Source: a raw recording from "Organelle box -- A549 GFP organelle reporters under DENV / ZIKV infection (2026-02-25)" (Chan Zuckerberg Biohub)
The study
Live A549 human lung adenocarcinoma cells, each well carrying one GFP-tagged organelle marker, were imaged in 3D every 6 hours on a spinning-disk confocal in two uninfected wells, one Dengue-virus well and one Zika-virus well. The collection allows organelle markers and cell morphology to be compared between infected and uninfected cells.

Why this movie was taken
It is one field of uninfected control well B1, one of 18 uninfected fields (wells A1 and B1) with this marker. Left panel: GFP-tagged EDC4, a marker for P-bodies, as the archive's maximum projection, which may not span the cells' whole depth. It is reduced in size and shown with gamma 0.7 and fixed contrast; the brightest parts can saturate. Right panel: label-free phase of the same field, a single plane, reconstructed from brightfield. Scale 0.352 µm per pixel. There are only 4 frames, at 0, 6, 12 and 18 h after the first frame, so cells can move, divide or detach unseen between frames. No correction for bleaching, drift or focus was added. No virus was added to this well. Fields of one well may overlap and are not independent replicates.

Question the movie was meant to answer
Without infection, how are the EDC4 signal and the cells' number, shape and arrangement at each time point, and do they change over 18 h?

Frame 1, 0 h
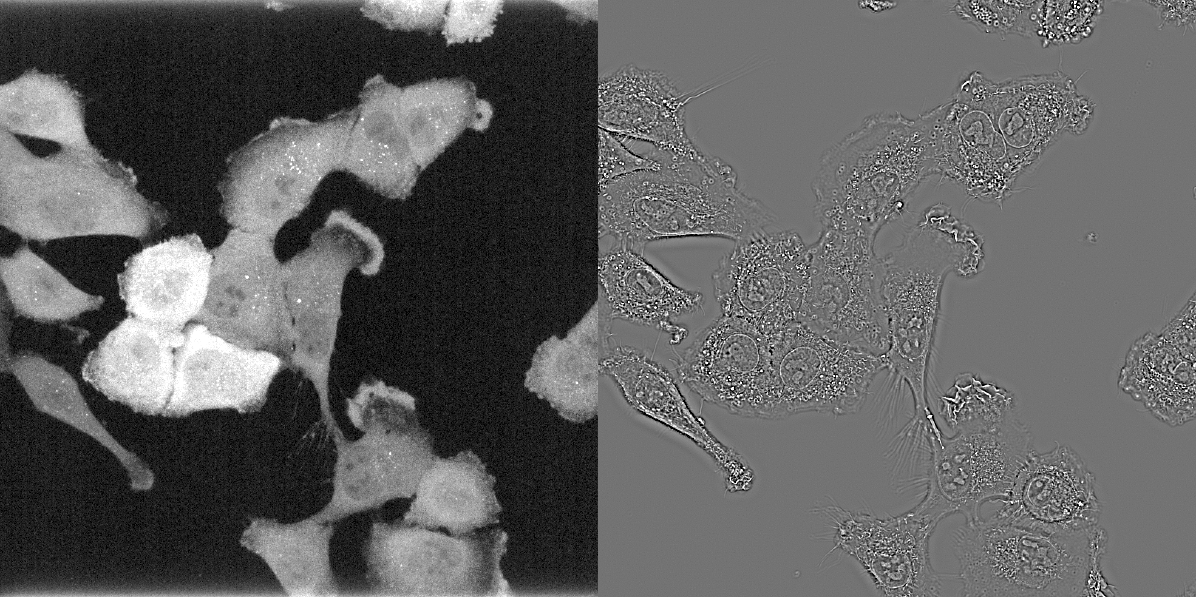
These A549 cells carry GFP-tagged EDC4, a scaffold that links the decapping enzyme DCP2 to its activator DCP1. In other work, EDC4 concentrates with decapping factors and untranslated mRNA in P-bodies, membraneless condensates that exchange molecules with a dissolved pool and change with translation, stress and the cell cycle. Flaviviruses have been reported to disturb them, so this virus-free well tests how much EDC4 and cell shape vary on their own over 18 h.

At the start, most EDC4 is dispersed: a diffuse signal fills each cell, with nucleoli as darker patches. The haze over nuclei may be nuclear protein or overlying cytoplasm merged by the projection. Small bright puncta, probably P-bodies, are numerous in the upper arc of cells but few in several neighbours. Three adjoining cells are far brighter overall, probably because they express more reporter; near-saturation there could hide puncta.

The culture is sparse, with connected islands and open substrate. Most cells are spread and attached, with intact nuclei and nucleoli in phase and no obvious rounded mitotic cell. Several look polarised for migration: two carry broad, ruffled lamellipodia, and one tapers into a tail beside thin fibres, probably retraction fibres left on the substrate.

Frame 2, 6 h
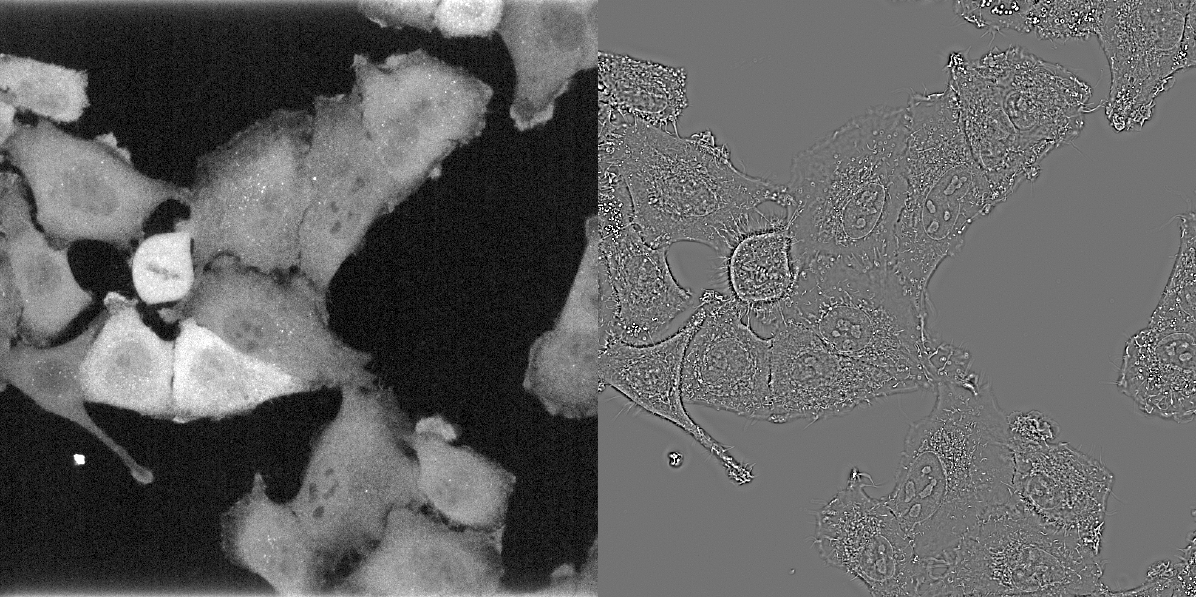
One cell has entered mitosis. It is probably the uppermost of the three bright EDC4 cells, judging by its brightness and position. It has rounded up to about 23 µm across, its nuclear outline is gone, and a narrow bar excludes EDC4 across its middle, which fits a metaphase plate seen edge-on. Fine fibres radiating around it in phase are probably retraction fibres that hold it to the substrate. Its EDC4 looks evenly dispersed, without clear puncta. P-bodies are known to disassemble before mitosis (PMC3534667), but this cell can't show it, because its bright interphase neighbours and the bright cells at 0 h lack distinct puncta too: strong diffuse signal probably hides them.

Its two bright former neighbours remain in interphase, and their nuclei still read darker than the cytoplasm, as at 0 h, so EDC4 stays mainly cytoplasmic there. The upper-arc cells have spread into a broader sheet and still carry puncta, but these are fainter and sparser per area, less than half as dense as at 0 h. That could be fewer or smaller P-bodies, or bleaching, focus and flattening. Diffuse signal is also modestly dimmer, with the same alternatives. Other cells have moved, rearranged their contacts and entered at the edges, so unaided migration already reshapes the islands within 6 h.

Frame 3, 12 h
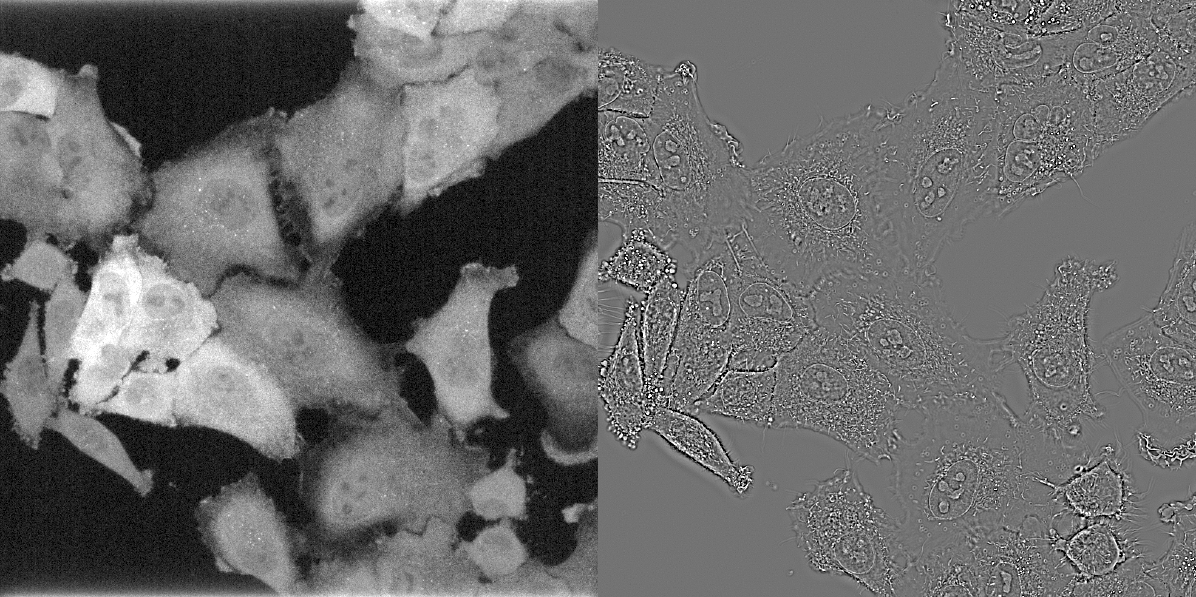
The bright cell seen in mitosis at 6 h has probably finished dividing, since no rounded bright cell remains and the bright group has grown to at least four. A nucleus-like darker patch low in its left cell may mark a fifth, which would need a second unseen division or an arrival. Which are the daughters is unclear. The two bright cells nearest the old mitotic site are flat, with nucleoli restored, but their nuclei are about as large as the mother's was (roughly 200 µm²). A smaller bright cell below them, with a nucleus of about 130 µm², is also a candidate. EDC4 again reads mainly cytoplasmic in the group, but I can't tell whether P-bodies have re-formed against that strong diffuse signal.

Near the lower edge, two small, rounded neighbours bristle with fibres, probably retraction fibres. They may be new daughters still respreading, though the division itself was not caught.

A few puncta persist in the upper-arc cells, where one cell's now lie around its nucleus. These two cells have pulled partly apart, leaving a dim strip crossed by fine strands, probably thin lamella. At the arc's far end one cell holds two abutting nuclei or lobes and two smaller rounded bodies, probably micronuclei or further lobes, a sign of an earlier faulty division that needs no virus. An elongated cell occupies formerly open substrate, while cells at the left have narrowed into spindles. Division and migration are therefore filling and remodelling the culture. Diffuse EDC4 is maintained, while distinct puncta have become rare.

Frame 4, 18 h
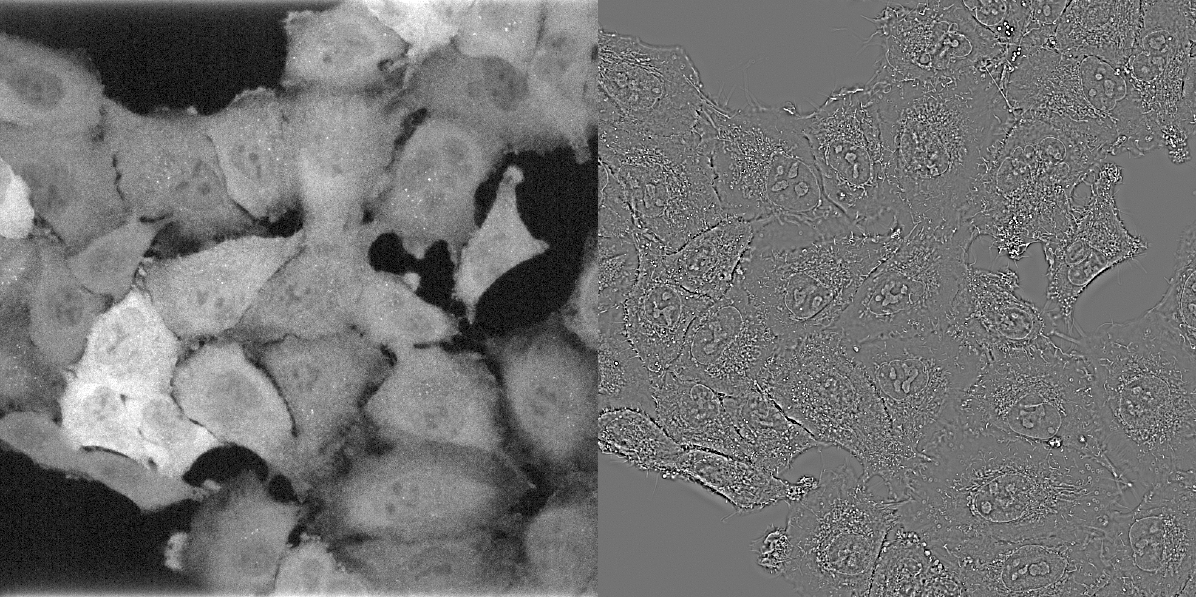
The uninfected cells have closed about two-thirds of the open substrate seen at 0 h, turning loose islands into one broad, connected sheet. Roughly a fifth to a quarter of the field is still bare, mostly in large gaps toward its margins. Within the sheet, neighbours meet along narrow seams with only small holes. More nuclei are in view. Division probably adds cells, but migration into the field and spreading also contribute, and a 6 h gap can't separate them. The two rounded neighbours near the lower edge are gone and flat cells occupy that area, which fits daughters respreading, though I can't trace them.

Part of the bright group has stayed together. Three cells remain very bright. A rounded-edged neighbour beside them and an elongated one above are dimmer but about equally bright. Either could be a former member that changed in thickness or reporter level, so the group's lineage is lost here.

EDC4 is still mostly diffuse, with nucleoli dark and sparse puncta, probably P-bodies, in some cells. They are clearest in one upper cell beside a remaining gap, whose nucleus looks lobed or multiple and which may be the one noted at 12 h. Over 18 h the diffuse EDC4 pattern holds while crowding and cell shape change greatly. Distinct puncta, however, became much sparser than at 0 h, without infection.

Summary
EDC4 links decapping factors in the cytoplasm. In other work it moves between a dissolved pool and P-bodies. In these uninfected A549 cells most tagged EDC4 stayed diffuse throughout, with a minority in small puncta, probably P-bodies, that became sparser after 0 h.

At 0 h, loose islands of spread cells extended ruffled lamellipodia over open substrate, and puncta stood out in the upper arc of cells. By 6 h one cell, probably from the trio with very bright EDC4, had rounded into mitosis, with a central bar that was probably the metaphase plate. By 12 h the bright group numbered at least four, consistent with a completed division, and two rounded neighbours elsewhere were perhaps new daughters. Meanwhile migrating cells drew apart, narrowed into spindles or occupied open substrate. By 18 h division, spreading and arrivals had together produced a broad connected sheet, with sizeable gaps left toward the margins.

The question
The movie answers this largely, for one field. All four frames show diffuse EDC4, darker nucleoli and puncta that vary between cells. Diffuse signal per cell area dropped by roughly 15%, mostly by 6 h. Puncta did change: counted against noise in moderately bright cells, they fell from about 8 per 1000 µm² at 0 h to 3 or 4 at 6 h, and the field average was near noise at 12 and 18 h, although a few cells still held clear ones. Three other uninfected fields, two of them from the other well, also lost at least half of their puncta density, so the fall is not peculiar to this field. Bleaching, focus, flattening and projection depth could contribute, so it is a change in detectable puncta rather than proven P-body loss. Any comparison with infected wells must allow for it.

Bare substrate fell from about 62% to 20% of the field, and visible cells rose from about 20 to 35 by my rough count, including those cut by the edge. Isolated, polarised cells give way to a sheet of mostly flat cells. The 6 and 12 h frames support division, yet entry from outside can't be separated from it. One field gives an example of uninfected variation, not its full range.

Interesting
1. Very bright EDC4 cells stay grouped, from three to at least four at 12 h, with three still very bright at 18 h. Expression level may be inherited by daughters, making the group a small clone. I am moderately sure of the grouping but unsure of the count and ancestry: a fifth nucleus may be present at 12 h, and the daughters can't be picked out. Frequent imaging with lineage tracking, and regrowth of sorted bright cells, would test it.

2. Detectable puncta fade within hours in four uninfected fields, while the cells spread and crowd. P-bodies may shrink as the culture settles or crowds, or flattening, bleaching and focus may lower their contrast. I am fairly sure of the fall but unsure of its cause. Full-depth counts at several plating densities, with EDC4 antibody staining and bleaching controls, would separate these.

3. One cell of the upper sheet at 12 h holds several nuclear lobes or micronuclei, and a similar cell at 18 h has the clearest puncta. An earlier faulty division could explain the nuclei, and a larger genome might change P-body content, but one cell can't show that. DNA staining with puncta counts in single and multinucleated cells would test it. The mitotic cell at 6 h, by contrast, can't test mitotic P-body dissolution, because equally bright interphase cells show no distinct puncta either.

